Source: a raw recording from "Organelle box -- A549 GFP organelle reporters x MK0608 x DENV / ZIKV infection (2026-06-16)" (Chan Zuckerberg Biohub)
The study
Live human lung adenocarcinoma A549 cells, each well carrying one GFP organelle marker and one mCherry virus reporter, are filmed in 3D on a spinning-disk confocal, with or without dengue or Zika virus, and with MK-0608 (a chemical inhibitor of viral genome replication) or DMSO vehicle.

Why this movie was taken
It is one field of many in a marker-by-drug-by-infection collection, not chosen for what it shows. Here cells are infected with dengue virus and given 30 uM MK-0608; other wells are uninfected or have DMSO. Top left: GFP-G3BP1, a stress granule marker (maximum projection, which may miss part of the cell depth). Top right: label-free phase, one plane. Bottom left: mCherry pAL40, a dengue infection sensor; from general knowledge, such sensors are anchored in the endoplasmic reticulum and move into the nucleus once cut by the viral protease. Bottom right: merge, GFP green, mCherry magenta. 0.353 µm per pixel. Four frames, at 0, 6, 12 and 18 h after filming began, a few hours after virus was added (dose not given). Gamma 0.7, fixed contrast; bright parts can saturate. No bleaching, drift or focus correction. Cells can move, divide or detach unseen between frames.

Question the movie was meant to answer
In dengue-exposed cells given MK-0608, do the distributions of the infection sensor and of G3BP1, and the cells themselves, change over 18 h, and in which cells?

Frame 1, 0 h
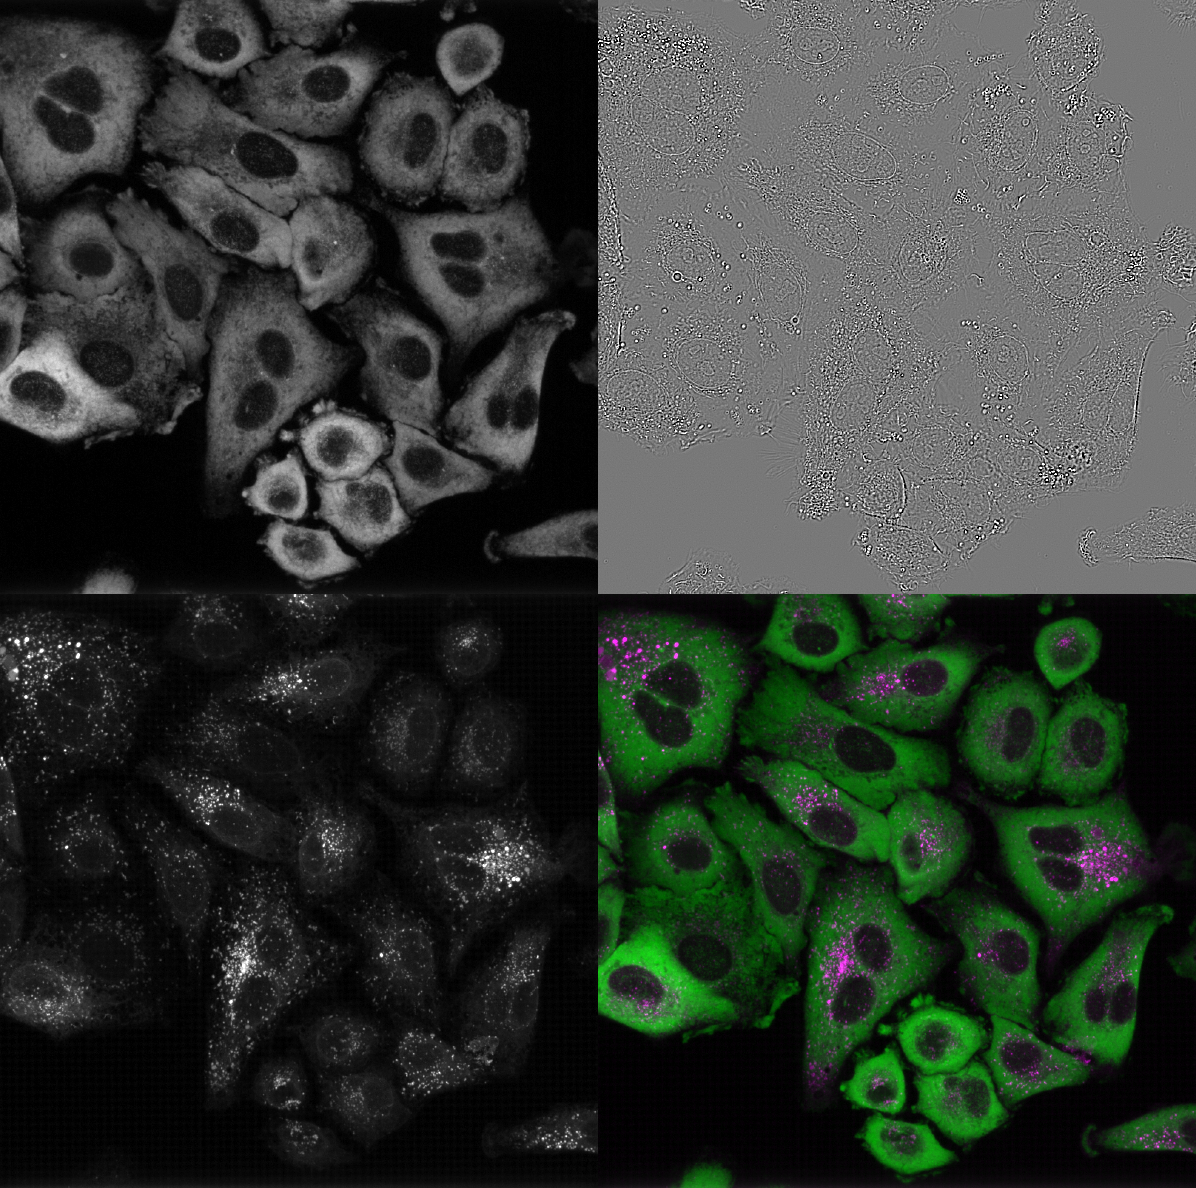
These A549 lung carcinoma cells carry two readouts of dengue infection. Incoming viral RNA is translated at the ER into a polyprotein that the viral NS2B-NS3 protease helps cut, and the NS5 polymerase then copies the genome. MK-0608, an adenosine analogue, should terminate those copies, leaving only the little protease made from incoming genomes. If enough protease builds up, it should free the ER-anchored mCherry sensor to enter the nucleus. G3BP1 is a cytosolic RNA-binding protein that condenses with stalled mRNAs into stress granules when translation initiation is blocked; in other work, dengue often suppresses this response.

At this point the cells show no sign of sensor cleavage or stress. G3BP1 is spread through the cytoplasm and excluded from nuclei, without clear granules, so translation is probably not broadly arrested. Nuclei are dark for the sensor, which forms a faint cytoplasmic haze with nuclear rims, as expected for ER, plus puncta clustered beside many nuclei. Those puncta are probably lysosomes holding acid-resistant mCherry, rather than viral structures. Most cells are spread and attached, several are binucleate, and a small group of compact cells looks brighter for G3BP1, perhaps because they are thicker. None of this tells us which cells took up virus.

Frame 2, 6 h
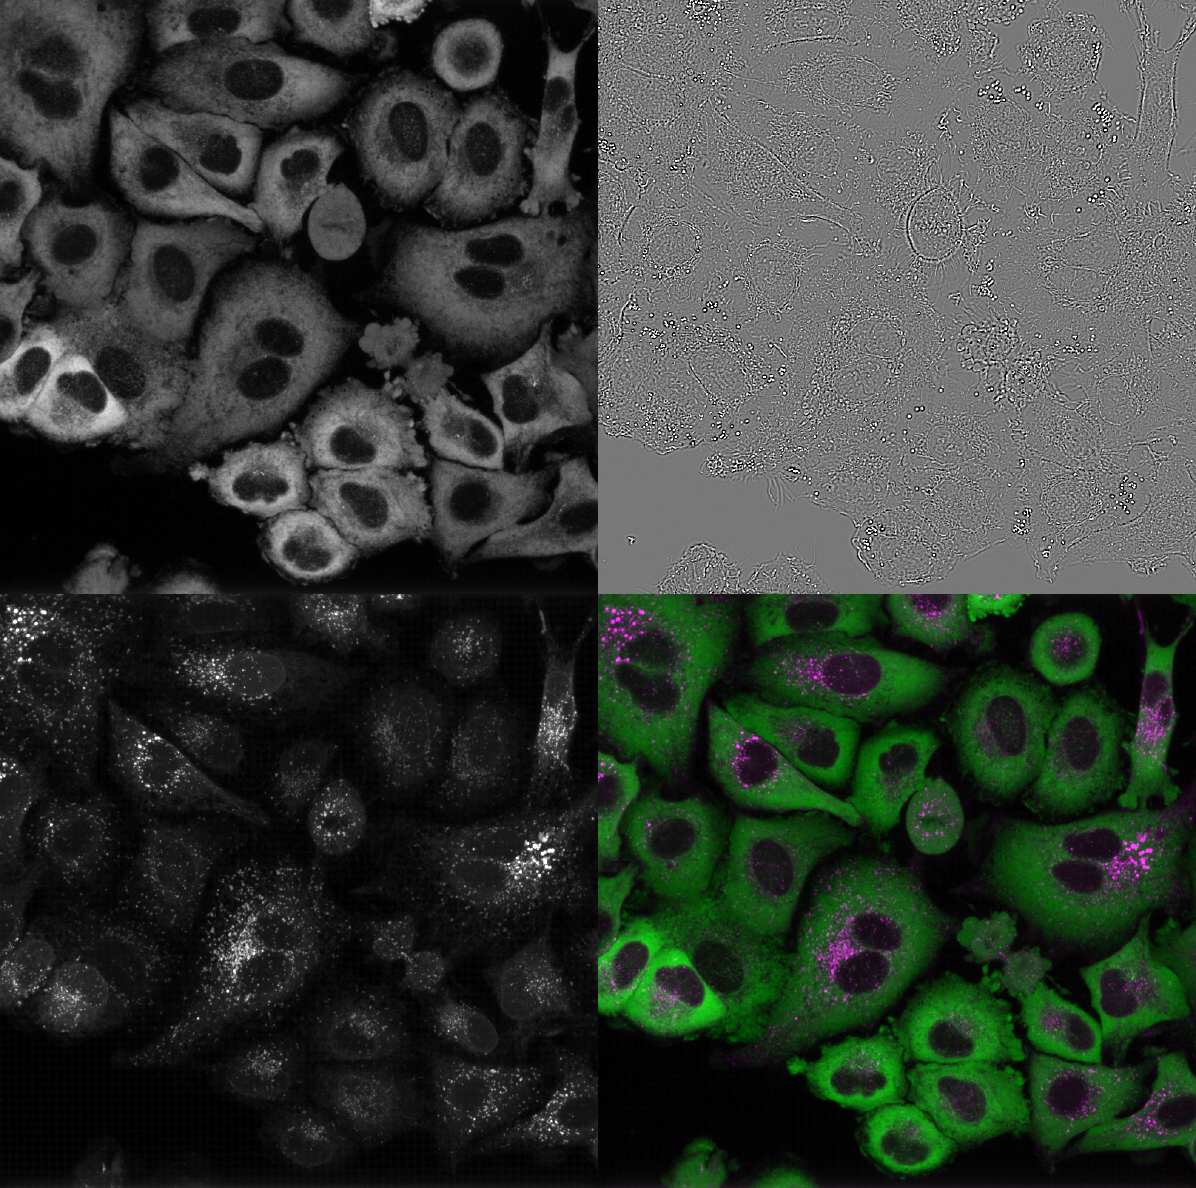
The cells are still cycling and moving, with no stress granule response. One cell beside the centre has rounded into mitosis: a dark bar, probably the metaphase plate, crosses its middle, and G3BP1 fills the rest because the nuclear envelope has broken down. Nearby, two small, lobed cells lie side by side. They are probably daughters blebbing through late cytokinesis, although dying cells could look similar. The very G3BP1-bright cell on the left now has an equally bright neighbour, suggesting division with inherited expression. In spread interphase cells G3BP1 remains smooth and cytoplasmic, so nothing indicates a broad translation block.

The sensor is still essentially uncleaved. A few nuclei, such as that of the upper spindle-shaped cell, carry a faint haze above the surrounding cytoplasm, but a similar share of nuclei do so in uninfected wells at this time, and the G3BP1-bright cell on the left already had its haze at 0 h. This haze is therefore no evidence of viral protease. In infected wells given vehicle instead of MK-0608, roughly a quarter to a third of nuclei are already clearly filled at this time, so protease is building up later here, as slowed genome copying would predict. The large binucleate cells keep dark nuclei and perinuclear puncta.

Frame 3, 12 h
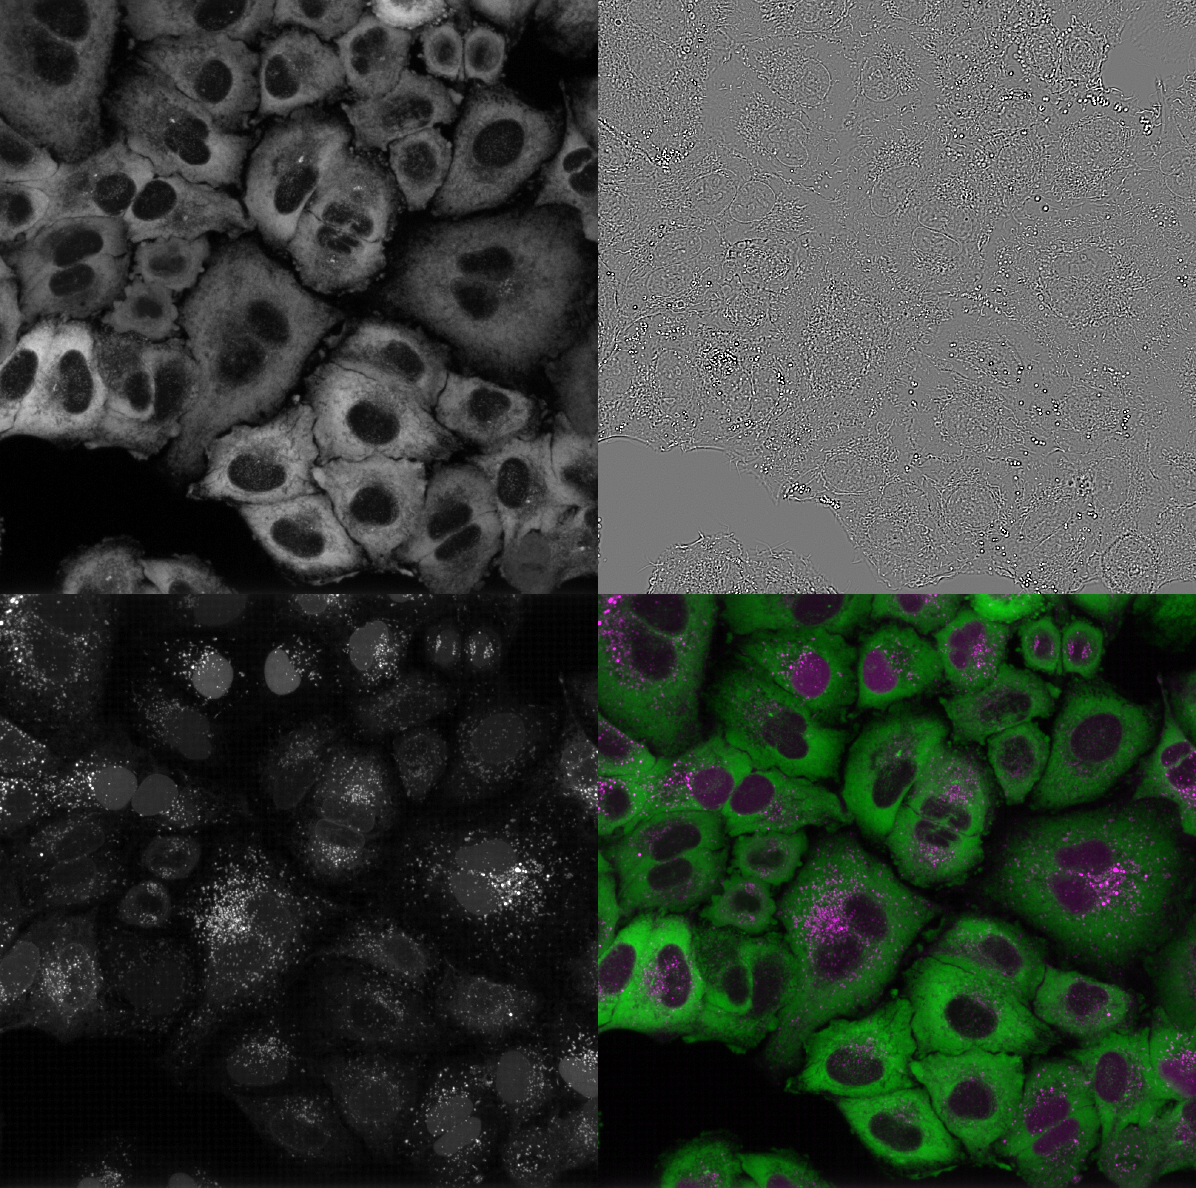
The sensor is now accumulating in the nuclei of a subset of cells, which is what ER-anchored mCherry should do once cut by viral protease. The large binucleate cell on the right is the clearest case: it still has its coarse perinuclear puncta, but both its nuclei have filled together, to nearly three times their 6 h level. The brightest nuclei belong to two neighbours near the top, where the spindle-shaped cell lay at 6 h. They may be its daughters, inheriting protease or cut sensor. Division alone is unlikely to load nuclei, because one small pair left of centre that looks newly divided keeps dark nuclei; a second small pair at the top right shows only a faint nuclear haze. No nuclei had filled in the uninfected wells at this time, with or without MK-0608, so background cleavage is an unlikely source. Filling is commoner in infected vehicle wells, which fits MK-0608 slowing replication without fully blocking it; protease from incoming genomes could also contribute.

G3BP1 stays smooth and cytoplasmic even in sensor-positive cells, apart from rare specks, so there is no stress granule response. The island has become more crowded through division and spreading, and another cell at its lower right edge is rounded in metaphase. Spread cells now occupy the site of the lobed pair, favouring cytokinesis over death.

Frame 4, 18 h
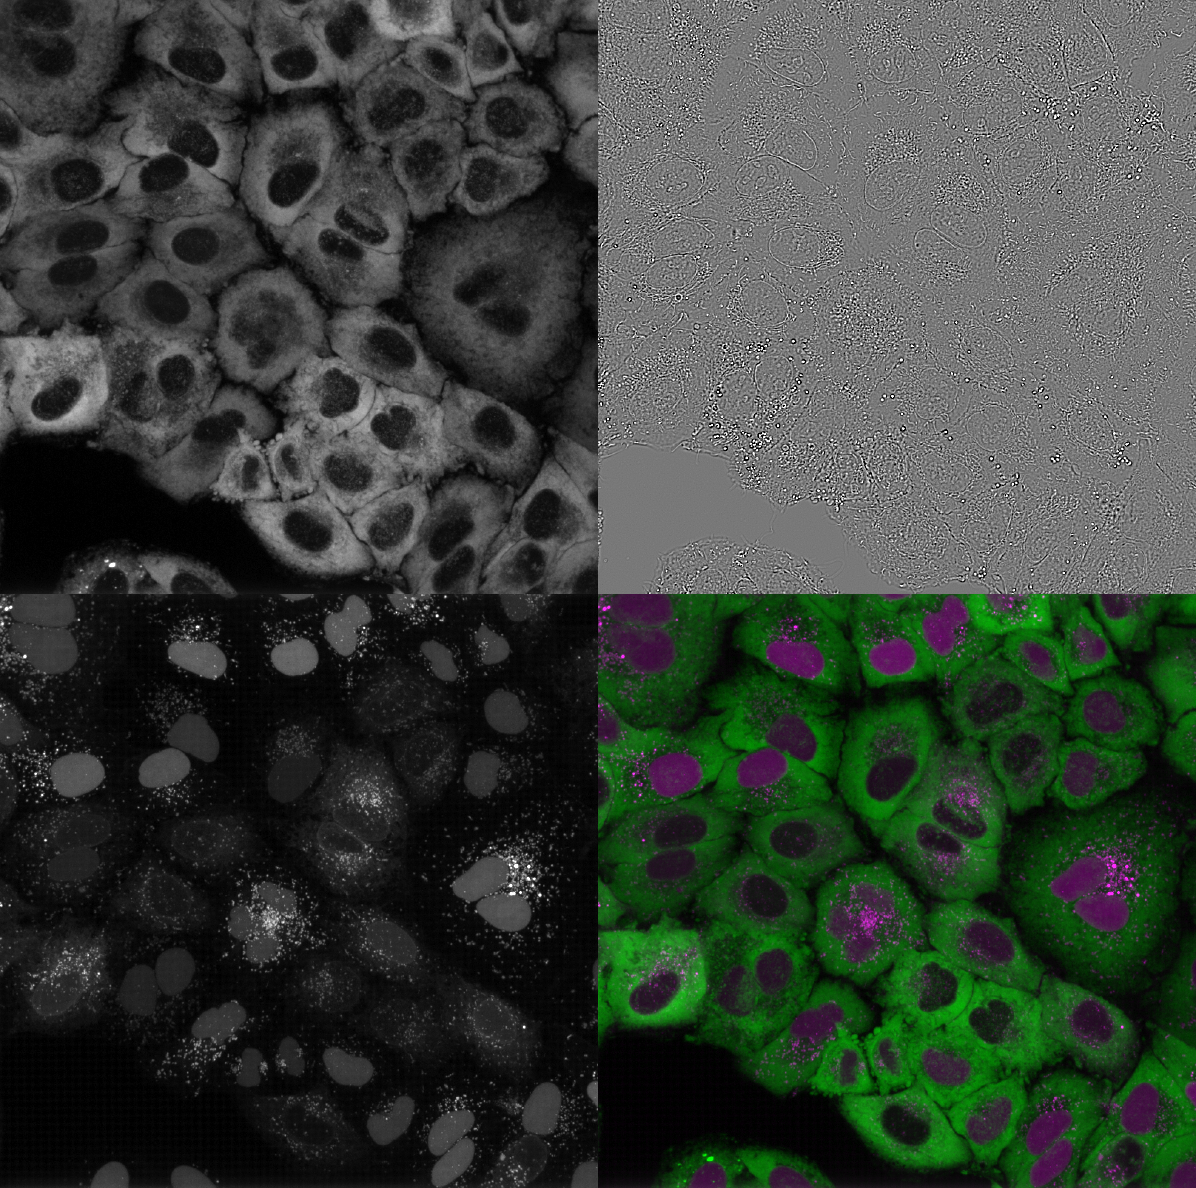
Cut sensor keeps accumulating in nuclei, and well over half of the measured nuclei are now clearly positive. Both nuclei of the large binucleate cell on the right have about doubled in brightness since 12 h, and nuclei along the top and in the lower part of the island have filled. The cytoplasmic haze around filled nuclei has dropped well below that around dark ones, so the ER pool is being converted to nuclear sensor and expression has not simply risen. The small pair near the top right, only faint at 12 h, is now sensor-positive; the other small pair has spread but kept dark nuclei, so division alone does not load them. In uninfected wells only a rare nucleus scores positive at this time, and weakly, so the rise depends on infection. Infected vehicle wells filled mostly by 12 h, so MK-0608 appears to delay protease build-up rather than prevent it, although one well per condition cannot settle this.

G3BP1 now forms a few bright foci in one cell at the bottom edge, whose nucleus is sensor-positive. They may be stress granules or other aggregates; most sensor-positive cells stay smooth. Comparable foci occur in scattered cells of infected vehicle wells and were not seen in uninfected ones. The large central cell has retracted, for unclear reasons, and the sensor now fills its nuclear material, which appears as at least three lobes instead of two oval nuclei. Two small blebbing neighbours at the colony edge, probably new daughters, already have sensor in their nuclei, so proliferation continues among sensor-positive cells.

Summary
In these A549 cells, dengue RNA translated at the ER should yield NS2B-NS3 protease, which frees the ER-anchored mCherry sensor to enter the nucleus. MK-0608 should stop genome copying and so limit protease. At 0 h the sensor lay in cytoplasmic haze, nuclear rims and probably lysosomal puncta, with dark nuclei. At 6 h faint nuclear haze did not exceed that in uninfected cells. By 12 h the sensor had clearly filled a subset (about a fifth of measured nuclei), including two neighbours near the top and, more weakly, the large binucleate cell on the right. By 18 h well over half were positive and had lost most surrounding haze, while others stayed dark. Uninfected wells stayed almost entirely negative, so sensor release is infection-dependent. It rose unevenly, through residual replication, incoming-genome translation or both.

G3BP1 stayed smooth and cytoplasmic in nearly all cells, giving no sign of a widespread stress granule response, in line with dengue's suppression of it in other cells (PMC5225315); bright foci appeared in one edge cell at 18 h. The cells kept dividing, as metaphase cells at 6 and 12 h and growing crowding show, and no clear death was seen.

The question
Largely answered for this field. The sensor moves from cytoplasm to nucleus in a subset of cells: not convincingly at 6 h, clearly at 12 h and widely at 18 h. The right-hand binucleate cell can be followed throughout and is the firmest example; the central binucleate cell follows by 18 h. The top cells and lower island also change, but their lineages are uncertain across six-hour gaps. G3BP1 changes clearly only in the bottom-edge cell at 18 h. The cells crowd and divide, and the large central cell retracts between 12 and 18 h. Sensor-positive cells are the best candidates for infected ones, since uninfected wells barely fill; dark cells could be uninfected or still below threshold. Infected vehicle fields filled earlier, with roughly a quarter to a third of nuclei positive at 6 h and most at 12 h, against none and a fifth here; another field of this well had half by 12 h. This fits a delay by MK-0608, but one well per condition cannot prove it. Reported MK-0608 EC50 values for dengue and related flaviviruses are 5–15 µM (PMC4862633), so incomplete block at 30 µM is plausible.

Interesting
1. Sensor state looks shared within a cell and perhaps among relatives. Both nuclei of the right-hand binucleate cell fill together and to the same level (12 and 18 h), and the two bright top neighbours may be sisters. Inherited protease, cut sensor or expression level could explain the sisters. I am confident about the binucleate cell, less so about sisters. Test: film every 10–15 minutes, track lineages and stain for NS3 and double-stranded RNA.

2. Perinuclear puncta do not predict nuclear filling. The two large binucleate cells are both rich in puncta from 0 h, yet the right-hand one fills by 12 h and the central one only by 18 h. The haze clears around filled nuclei while puncta persist, as if protease reaches the ER pool but not sensor already in lysosomes. Moderately sure. Test: LAMP1 co-staining and a protease-resistant sensor.

3. The mitotic cell at 6 h may have produced the closely paired, folded nuclei nearby at 12 and 18 h. Failed cytokinesis could supply this field's binucleate cells, but adjacent daughters are equally possible. Low confidence. Test: a membrane marker and faster filming, with and without virus and drug.

